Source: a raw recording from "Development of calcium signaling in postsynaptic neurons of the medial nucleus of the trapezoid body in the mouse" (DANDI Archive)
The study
The authors image calcium in brainstem slices from mice aged one day to three weeks, spanning hearing onset at about day 12, while giving transmitter receptor agonists or trains of electrical stimuli. The medial nucleus of the trapezoid body (MNTB) is an auditory relay of glycinergic neurons, each driven by a giant glutamatergic synapse, the calyx of Held.

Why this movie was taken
It is one of many recordings across ages and agonists, not chosen for what it shows. Here AMPA, an agonist of AMPA-type glutamate receptors, is applied to a slice from a male mouse at postnatal day 7; time and dose are not stored. Widefield GCaMP fluorescence, brighter when calcium rises; no structure is labelled. Left: fluorescence, fixed contrast, not bleach-corrected. Right: dF/F against each pixel's first 40 s, smoothed, roughly bleach-corrected, background not subtracted; black -8%, dark grey no change, white +24%. Motion is uncorrected: on the right, paired light and dark edges suggest tissue movement, slowly darkening cells may be bleaching, bands or uniform shifts may be optical. 199 frames, about 3 s apart, 0 to 595 s; pixels binned 4x4. Scale not recorded; view may be rotated or mirrored.

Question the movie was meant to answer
Does calcium in MNTB neurons at this age change when AMPA is applied, and if so when and in which cells?

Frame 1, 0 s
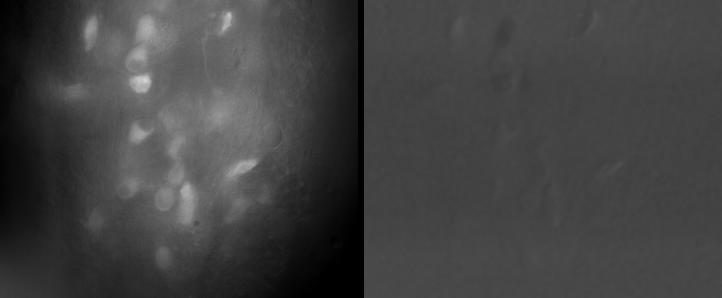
The MNTB neurons here sit in a postnatal day 7 slice, about five days before hearing onset. Around this age, other work shows, most principal neurons have one dominant developing calyx of Held, although extra excitatory inputs are often still being pruned [PMC6722190]. Its glutamate opens AMPA receptors on the soma; the neuron then fires and releases glycine onto its own targets. Bath AMPA bypasses the calyx and tests the postsynaptic side directly. Calcium could enter through calcium-permeable AMPA receptors, through voltage-gated channels opened by depolarization, or both, while pumps, exchangers and stores would clear it. GCaMP reports only the net result.

Roughly fifteen to twenty somata are visible, round to elongated, some blurred because they lie deeper in the slice. A few have a dimmer centre inside a brighter rim, as expected when GCaMP stays out of the nucleus; others glow throughout, which could reflect strong expression, nuclear filling, raised resting calcium or poor health. Raw brightness alone cannot separate these.

The neurons appear to be at baseline: dF/F is almost uniformly near zero, and no soma stands out as a filled bright body. The faint paired edges fit slight tissue movement. Because this frame belongs to its own reference period, the flatness shows no transient now, not that resting calcium is low.

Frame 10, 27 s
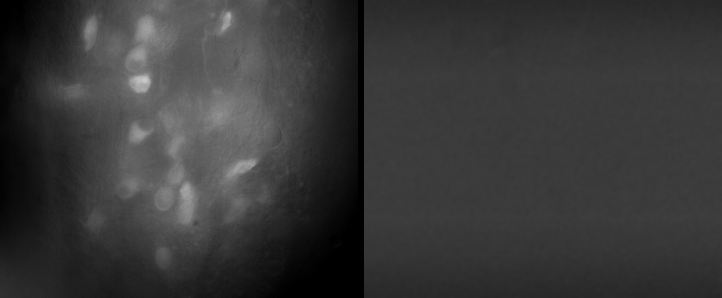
The MNTB population stays at baseline, with one brief, local exception. Near the top, calcium probably rises in the lower half of the blurred soma just above the dim-centred cell: a compact spot appears at 9 s, spreads and peaks about 4-5% up at 12 s, is still present but weaker at 15 s, and has gone by 18 s. Its neighbours do not join in, so it does not look like a bath-agonist response, which should reach many neurons and last longer.

A spontaneous event could produce it, such as a short burst of firing, calcium released from stores, or activity in a glial process or dendrite overlying the soma. Widefield blur prevents a choice, and a drifting particle is not excluded, although spreading within one place and then fading there fits it less well. Recovery within 3-6 s would fit working calcium clearance.

The paired edges fade toward the middle of the reference period, as they must when the tissue creeps steadily through its average position, so they do not show that it has settled. The field-wide dimming and bands are probably optical. No AMPA response is evident yet.

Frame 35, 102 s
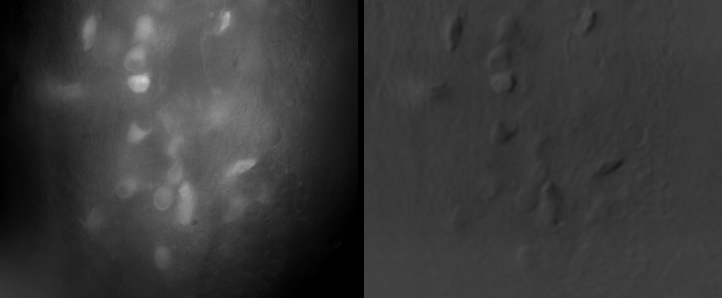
The MNTB neurons still show no calcium response: through 102 s no soma brightens as a whole, and the brief event near the top does not recur. Either AMPA has not yet reached these cells at an effective dose, or any calcium entry is too small for GCaMP to report above the drift. The recording cannot separate these because the application time is unknown.

What does change is slow and shared. Nearly every soma gains a light edge on one side and a dark edge on the other, in the same orientation, and these strengthen steadily. The upper and lower cells are displaced by the same amount, which fits the whole slice creeping in one direction. The elongated cell at upper left, the triangular cell and the spindle-shaped cell also darken across much of their bodies. Bleaching, with drift or slight defocus, is the likeliest cause; falling resting calcium is possible but unsupported.

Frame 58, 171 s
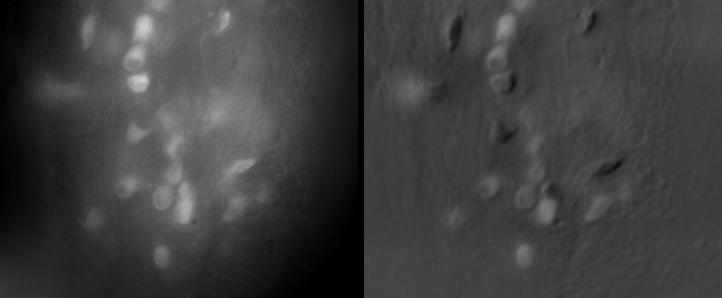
Calcium now rises in many MNTB neurons within seconds of each other, the first population response. The far-left blurred cell leads: it starts at about 159-162 s and is close to its full rise by 171 s. The blurred soma near the top, the lowest soma and the lower part of the tall body follow at about 165-168 s, then the dim-centred cell, the chain through the middle and several blurred cells on both sides. Filled bodies rather than paired edges rule out drift as the main cause. A staggered onset spread over roughly ten seconds in scattered cells fits AMPA arriving in the bath, with calcium entering through AMPA receptors, voltage-gated channels or both; the stagger may reflect depth in the slice or sensitivity. Spontaneous network activity is less likely but not excluded, since application time is unknown.

The response is selective. The bright cell below the dim-centred one, the triangular, spindle-shaped and upper-left elongated cells, and the one at upper right do not join. Most were already bright, so their calcium or GCaMP may be near ceiling, or they may be unhealthy or insensitive. In the tall bright body, only the lower part responds, suggesting two abutting cells.

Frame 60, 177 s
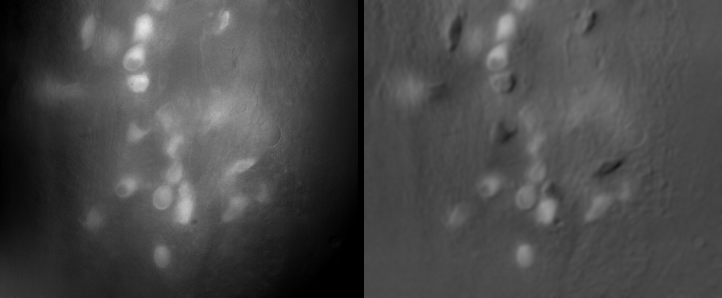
Calcium is still climbing in the MNTB neurons that responded, and more sources are joining. The dim-centred cell brightens most clearly in its cytoplasm; the nuclear centre rises at about the same time but less, consistent with little GCaMP in the nucleus or with light from cytoplasm above and below it. The round soma beside the tall body goes from a faint rim at 171 s to a filled disc by 177 s, and the chain above it, the lowest soma and the blurred cells at lower left and lower right also strengthen. The far-left blurred cell has levelled off, so the cells differ in timing.

A blurred cell beside the upper-left elongated one becomes clearer, and a diffuse glow grows right of centre. The tissue between the cells has also risen by about 1-4% since 171 s, most in the middle of the nucleus. Deeper somata and neuropil probably contribute, though light scattered from the bright somata will add to it.

A climb over several seconds without decay fits agonist building up and entry outpacing clearance better than one brief burst. The triangular, spindle-shaped and elongated cells still do not respond.

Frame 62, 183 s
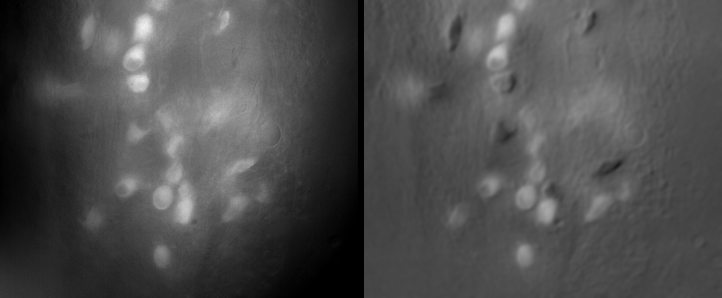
The responding MNTB neurons no longer move together. The blurred soma near the top and the lower part of the tall body are near a ceiling over their surroundings, so entry and clearance there are probably coming into balance, or AMPA receptor desensitization or channel inactivation is slowing entry. In others calcium is still rising: the round soma brightens by almost half again between 177 and 183 s, the dim-centred cell and the lowest soma gain further, and the middle chain and lower-right cells are well short of levelling. These differences could reflect depth, agonist arrival or receptor number.

The far-left blurred cell stands level to slightly weaker, whereas both blurred cells at lower left still gain. In the dim-centred cell the nuclear centre follows the cytoplasm at lower amplitude.

The diffuse glow right of centre strengthens and the tissue between the cells rises with it, most within the nucleus and least toward the dark margins. Neuropil or deeper somata are probably beginning to load with calcium, with scattered light adding to the effect. The triangular, spindle-shaped and upper-left elongated cells remain unresponsive.

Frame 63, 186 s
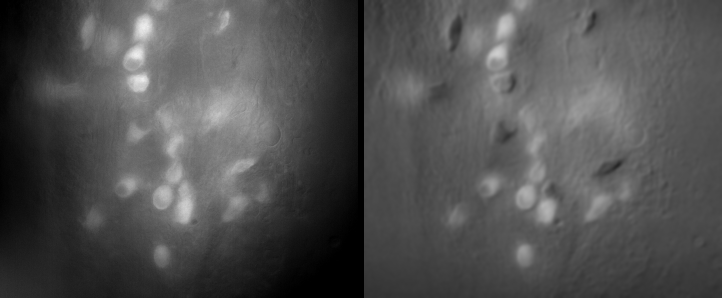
The responding MNTB neurons split between holding and climbing. From 183 to 186 s the blurred soma near the top and the lower part of the tall body stay level, while the round soma, the middle chain and the lower-right cells still gain on their surroundings, and none clearly recovers. A level held for several seconds, longer than the brief event near the top lasted, fits continuing entry matched by clearance while AMPA remains around the cells. It does not show which entry route dominates.

The tissue between the cells rises too, especially through the middle and toward the diffuse glow right of centre. Part of this one step resembles the frame-to-frame brightness flicker seen before the response, but the rise continues the trend since 171 s. Neuropil and deeper neurons loading with calcium could produce it, and scattered light from the somata would add to it.

The triangular and spindle-shaped cells gain nothing over their surroundings, so their lack of response is not simply a delay of a few seconds.

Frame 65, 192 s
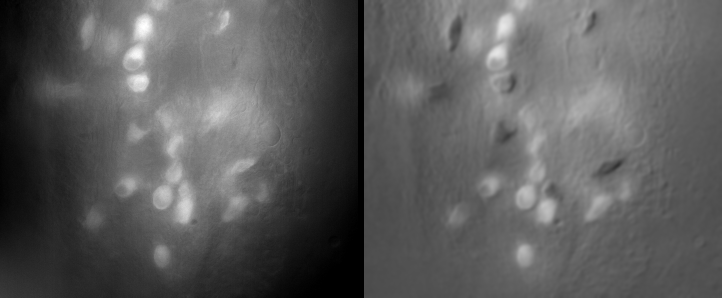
The tissue between the somata is now the main thing changing in this MNTB: by 192 s it has risen by about 3-9% from its starting level, most in the upper and middle parts and in the diffuse glow. This rise began with or just after the somatic one and climbs more slowly, so it is probably neuropil, dendrites and out-of-focus neurons loading with calcium, with some light scattered from bright somata. A purely optical change is less likely, because the dark margins rise little and the glow rises most.

Among the somata, the blurred one near the top, the lower part of the tall body and one lower-left cell hold level over their surroundings about 20 s after the population response appeared. The chain, the lowest soma, the lower-right cells and the dimmer lower-left cell still gain. The far-left cell also keeps its level, so nothing here shows earlier recovery on that side.

The triangular and spindle-shaped cells remain unresponsive.

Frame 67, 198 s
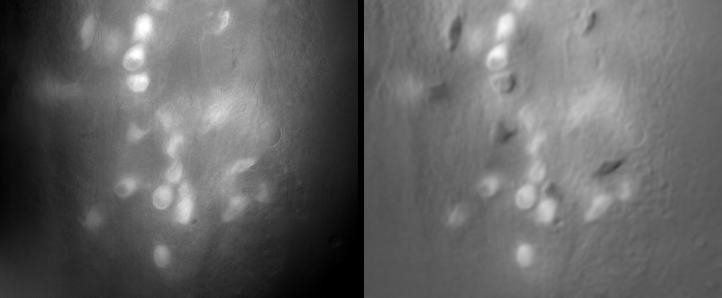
Calcium continues to spread through the MNTB tissue at 198 s while the first responders hold. The blurred soma near the top, the dim-centred cell, the round soma and one lower-left cell stay level or nearly so over their surroundings. The middle chain, the lowest soma and the cells at lower right still gain. Nearly 30 s after the population response appeared, this fits AMPA still driving entry, with cells reaching balance at different times. Slow unloading of calcium from buffers or stores could also help sustain it. Desensitization, if present, has not ended the response.

The tissue between somata has reached about 5-11% above its start, and the diffuse glow about 15%. No new cell bodies resolve in it, which fits dendrites, terminals or glia as well as neurons too deep to resolve; scattered somatic light adds an unknown share.

The far-left cell is about level within the noise. The triangular and spindle-shaped cells still show no rise beyond their surroundings.

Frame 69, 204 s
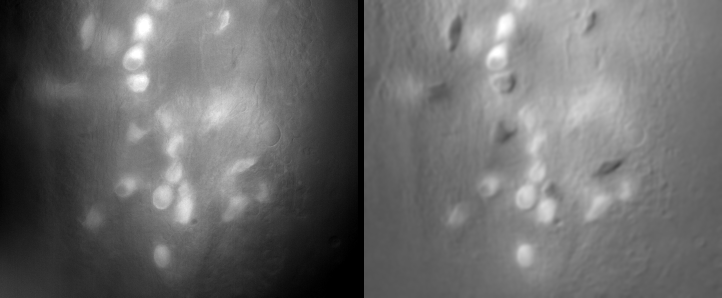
The MNTB as a whole is still loading between 198 and 204 s. The middle chain and the lower-right cells continue to gain over their surroundings, and the tissue between cells and the diffuse glow rise by a further 1-2%. The dim-centred cell, the lowest soma and the round soma are level, while the blurred soma near the top and the lower part of the tall body, among the first to fill, begin to stand out slightly less. Part of that is the rising surround; part may be receptor desensitization or clearance catching up.

More than 30 s of elevated calcium is informative because AMPA receptors desensitize within milliseconds at high agonist concentrations. In other work an auxiliary subunit, TARP gamma-2, reduces desensitization at low agonist concentrations [PMC5554777], so a dilute bath dose could sustain a steady current. If AMPA is still present, that current is probably enough to keep these cells depolarized and calcium entering, directly or through voltage-gated channels. Slow clearance could contribute, and the movie cannot separate the two until the agonist's timing is known.

The triangular and spindle-shaped cells remain unresponsive.

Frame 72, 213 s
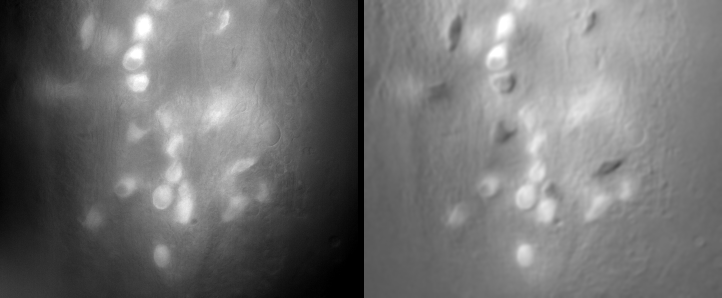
The MNTB response is near its overall height at 213 s. The tissue between the cells stands about 7-14% above its starting level and the diffuse glow about 18%, nearly as large a relative rise as in many somata. A brighter lamp should lift already bright cells most, yet the triangular and spindle-shaped cells gain less than the tissue around them and the dark margins rise little. The lift is therefore probably fluorescence from calcium-loaded neuropil, deeper neurons or glia, blurred across the field, rather than an optical shift.

The somata differ in phase. The middle chain and the lower-right cells are still gaining over their surroundings. The dim-centred, round and lowest somata roughly hold. The blurred soma near the top, the lower part of the tall body and one lower-left cell stand out about 10% less than at their best, where clearance or receptor desensitization may be gaining, although the rising surround also lowers their contrast. The far-left cell shows no decline beyond the noise.

The oblique streak in the diffuse glow could be a deeper neuron or a bundle of processes holding calcium. The triangular and spindle-shaped cells remain unresponsive.

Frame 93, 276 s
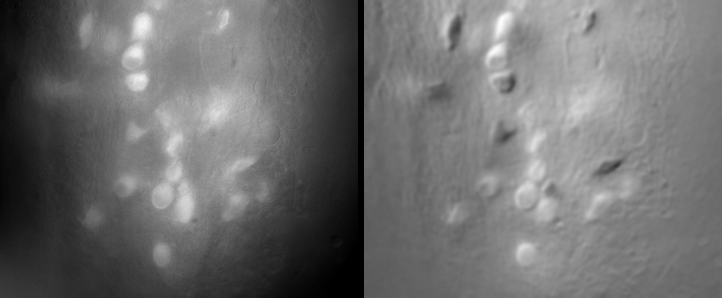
The MNTB response passes its peak and starts to subside, and the responding somata begin to swell. Overall brightness tops out at about 225-235 s in the somata and the tissue between them, then falls; by 276 s most somata keep roughly half to three quarters of their best contrast, and none is clearly back to baseline. Over the same time the round soma's outline grows by about 18% in area and the lowest soma's by about 13%, while the triangular and spindle-shaped cells do not grow. Growth confined to responders is hard to explain by defocus. Salt and water entering during prolonged depolarization is the likely cause, though how water enters neurons is debated [PMC8536653].

Swelling matters for the calcium reading because it dilutes GCaMP. Light summed over the whole lowest or round soma falls only by several percent from its peak, whereas brightness per area falls by about 15-20%. So much of the dimming need not be calcium clearance, though pumps and exchangers, AMPA washing out or receptors passing less current may contribute, as may bleaching.

The brighter rims now around the round and lowest somata largely mark the outward growth of their edges. The upper cells still look brightest, with drift adding edges there. The tissue and the diffuse glow also fade slowly.

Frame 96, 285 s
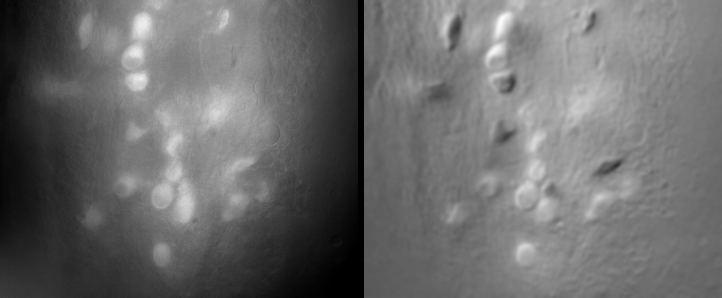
The MNTB neurons continue their slow recovery, with little change from 276 to 285 s. Calcium remains above baseline in the blurred soma near the top, the dim-centred cell, the middle chain, and the round and lowest somata, which keep their brighter rims. No cell re-fires or joins.

The small further dimming is shared by the tissue between the cells and the diffuse glow, so it cannot be credited to calcium clearance in particular neurons.

The slow tail, more than 110 s after the response appeared, is informative: in healthy neurons, other work finds that brief calcium loads usually clear within seconds, as the early spontaneous-looking event did here. Some entry therefore probably persists, through lingering AMPA or incomplete repolarization, although slow extrusion or release from mitochondria could also prolong it. Drift at the upper cells may exaggerate what remains. The triangular and spindle-shaped cells stay dark, with no delayed response.

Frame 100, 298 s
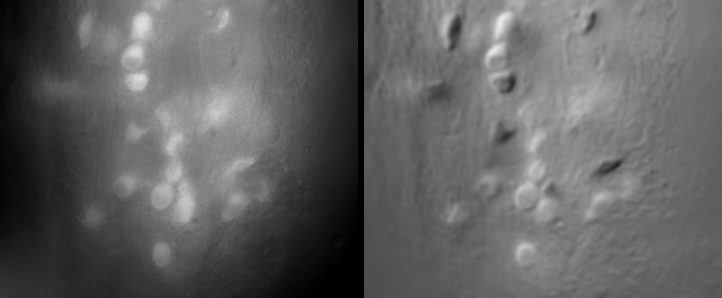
The responding MNTB neurons keep dimming and swelling between 285 and 298 s, with no distinct new calcium event. The lowest soma has grown to about 19% and the round soma to about 23% above their starting areas, and the dim-centred cell has begun to enlarge, while the triangular and spindle-shaped cells have not. All the main responders still stand out above the surrounding tissue.

The dim-centred, round and lowest somata lose a further 4-5% of their contrast, at about the same pace as before 276 s, so the decline has not flattened. The light summed over the lowest soma hardly changes meanwhile. Dilution of GCaMP in a swelling cell therefore explains at least part of this decline, and calcium clearance may be small. Continuing sodium load would sustain both the swelling and residual calcium entry, though this movie reports neither sodium nor current.

The tissue between cells and the diffuse glow also darken; part of that is a brief optical step and part probably bleaching or clearance in neuropil. The triangular and spindle-shaped cells remain dark, still without a delayed response.

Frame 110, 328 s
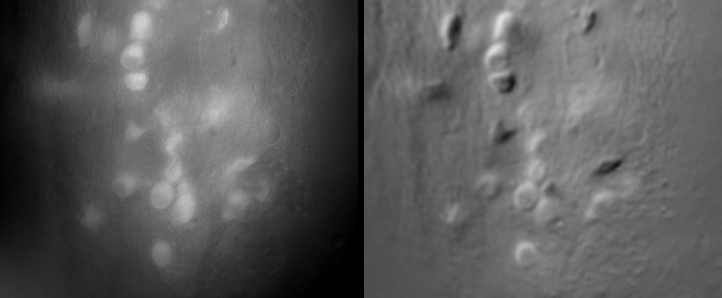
The responding MNTB neurons go on swelling through 328 s while their brightness falls. The round and lowest somata are now about 30% larger in outline than before the response, one blurred lower-left cell about 20% and the dim-centred cell about 12%; the triangular and spindle-shaped cells are unchanged. No cell is newly recruited.

The lower brightness of responders' interiors is therefore at least partly dilution of GCaMP in a larger volume, and the bright rims form where an expanding edge covers tissue that was darker before. Slice drift shifts that rim toward one side, which is why it looks like a crescent on the lowest soma and the blurred soma near the top. A crescent here does not mean calcium has returned to baseline: averaged over the whole moving cell body, the lowest, round and dim-centred somata still exceed their starting contrast by about a third or more.

The slice itself no longer moves as one piece. Cells at upper left have shifted farther than those at lower right, as if the tissue were expanding, which swelling of many cells would produce, although uneven settling could too. The diffuse glow fades with the background.

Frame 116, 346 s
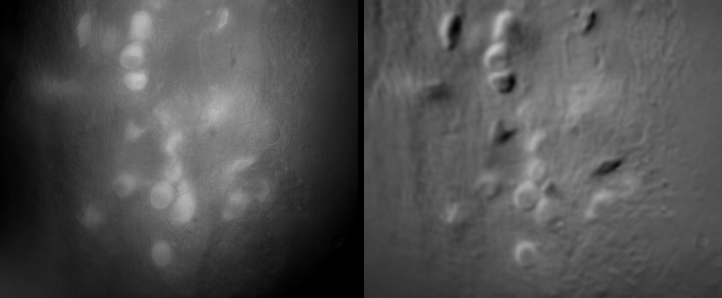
The responding MNTB neurons are still enlarging between 328 and 346 s: the lowest soma reaches nearly 40% and the round soma about 32% above their starting outlines. No cell is newly recruited and none fires again. The dip in brightness at 346 s covers the whole field for a single frame and is optical.

The lowest soma now looks like a crescent with an interior near background, but that shape comes from a growing cell that has also shifted with the slice. Averaged over its body it remains about a third brighter than before the response, and the light summed over it is well over its starting total. Calcium is therefore probably still raised there, unless swelling or a small focus change has brought more indicator into view. The round and dim-centred somata, the middle chain and the lower-left and lower-right cells likewise have not clearly recovered.

Persistent swelling nearly three minutes after onset suggests these neurons remain loaded with salt, so a lingering AMPA current or incomplete repolarization would fit; slow extrusion by a taxed sodium pump is another possibility. The triangular and spindle-shaped cells remain dark and unswollen.

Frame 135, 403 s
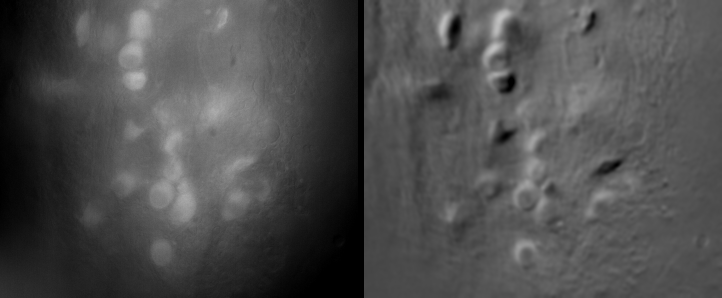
Swelling is now the clearest change in the responding MNTB neurons. By 403 s the lowest soma's outline is more than half again as large as before the response, the round soma's about 40% and the dim-centred cell's about 23% larger, and the lower chain cell and the lower part of the tall body have grown by roughly a fifth. The triangular and spindle-shaped cells keep their size, and the enlarged outlines have not become blurrier, so defocus is a poor explanation. No second response appears.

Their brightness per area continues to fall, to about 10-30% above the starting contrast in these somata. Because the same GCaMP is spread through a bigger cell, and bleaching continues, this decline overstates any calcium recovery. The light summed over each of these bodies is still above its starting total.

The round soma's nearly complete rim and the upper chain cell's one-sided edge both fit growth combined with slice drift. The tissue between cells keeps darkening slowly, by clearance, bleaching or both.

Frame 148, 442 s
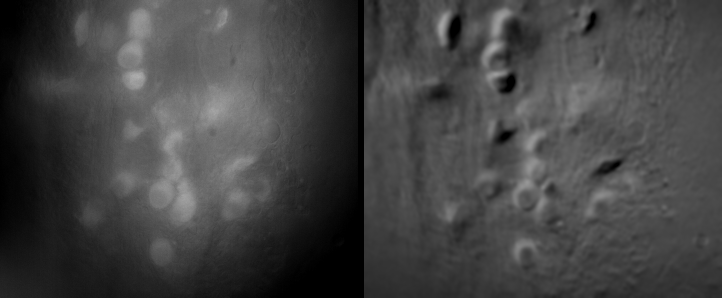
The responding MNTB neurons keep growing between 403 and 442 s: the lowest soma reaches nearly 70%, the round soma about 46% and the dim-centred cell about a third above their starting outlines, while the spindle-shaped cell is unchanged and the triangular cell nearly so. No soma fills again, no new cell joins, and no brief event like the early one near the top appears. The step down at 442 s is a brief field-wide flicker.

Their rims and the faint lift of the lower chain cell are therefore not a fixed offset; they accompany a continuing change in cell size. Continued swelling four and a half minutes after onset suggests that these neurons are not restoring their ion balance. A persistent AMPA current, a sodium pump short of energy or early excitotoxic injury could each cause this, and none is measured here. Dilution and bleaching hide how much calcium remains, but summed light still exceeds its starting level in the lowest and round somata.

The triangular and spindle-shaped cells remain dark, which makes a merely delayed response unlikely.

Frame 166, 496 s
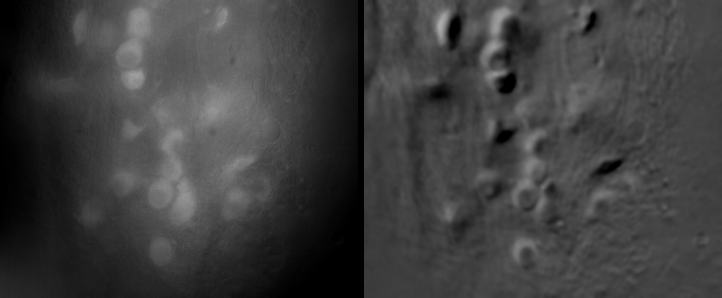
The responding MNTB neurons have swollen further by 496 s: the lowest soma is about 80%, the round soma more than half and the dim-centred cell nearly half again as large in outline as before the response. The spindle-shaped cell has not grown, the triangular and upper-left elongated cells by only about 10-15% and the bright cell below the dim-centred one by about 20%. No soma fills again, no cell joins, and no brief local event appears.

Brightness per area in the lowest and dim-centred somata is now close to where it began. That is not proof of recovery, because the indicator is diluted and bleached; light summed over the lowest soma is still about a third above its starting total. Silence more than five minutes after onset cannot tell recovered cells from swollen, damaged or depolarized ones that can no longer respond.

The triangular and spindle-shaped cells and the bright cell below the dim-centred one stay well below their starting level. Bleaching probably contributes. If their GCaMP was calcium-bound from the start, it would absorb more light and perhaps bleach faster, which would fit the near-ceiling idea but does not prove it.

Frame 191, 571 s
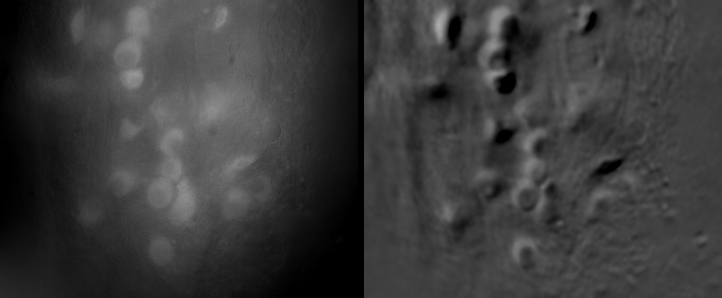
The responding MNTB neurons continue to swell slowly from 496 to 571 s. The lowest soma's outline is now about 90% larger than before the response and those of the round and dim-centred somata about 60% larger; the spindle-shaped cell has kept its size, and other bright non-responders have grown by a quarter or less. No soma fills again, no new cell joins, and no brief local event appears.

The rims and the lower chain cell's faint lift therefore belong to cells that are still changing, not to a fixed offset. Brightness per area keeps slipping as GCaMP bleaches and is diluted, so it no longer measures calcium cleanly.

So far this movie shows one population response, starting at about 159-171 s and peaking near 225-235 s, followed by swelling of the cells that responded. Both are probably driven by AMPA. The calcium decline cannot be timed, because dilution and bleaching mimic it. Without a second stimulus, these frames cannot show whether the responders remain excitable or whether the non-responders were near GCaMP's ceiling, unhealthy or insensitive to AMPA.

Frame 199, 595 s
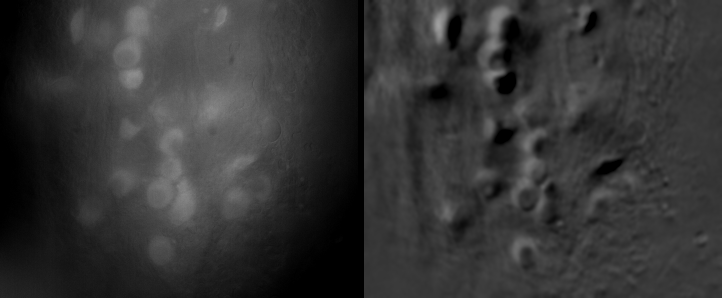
The responding MNTB neurons end the recording swollen: at 595 s the lowest soma's outline is nearly twice its starting area and those of the round and dim-centred somata about 1.6 times. If they grew equally in all directions, their volume roughly doubled or more. There is no shrinkage back, no soma fills again, none is newly recruited, and no brief local event appears. The slight dimming at 595 s covers the whole field and is probably optical.

For the question asked, many neurons at this age showed a calcium rise beginning at about 159-171 s and peaking near 225-235 s, most likely to AMPA, with a broad rise in the tissue between them. Its link to AMPA rests on timing shared across cells, because the application time is unknown, and the entry route stays open. Whether calcium recovered is uncertain: brightness per area returned near its start, but summed light over the lowest soma remains about 30% above baseline despite bleaching. The triangular and spindle-shaped cells show no rise of their own even when followed through the drift. The bright cell below the dim-centred one and the upper-left elongated cell gained at most a few percent, which light from responding neighbours could explain.

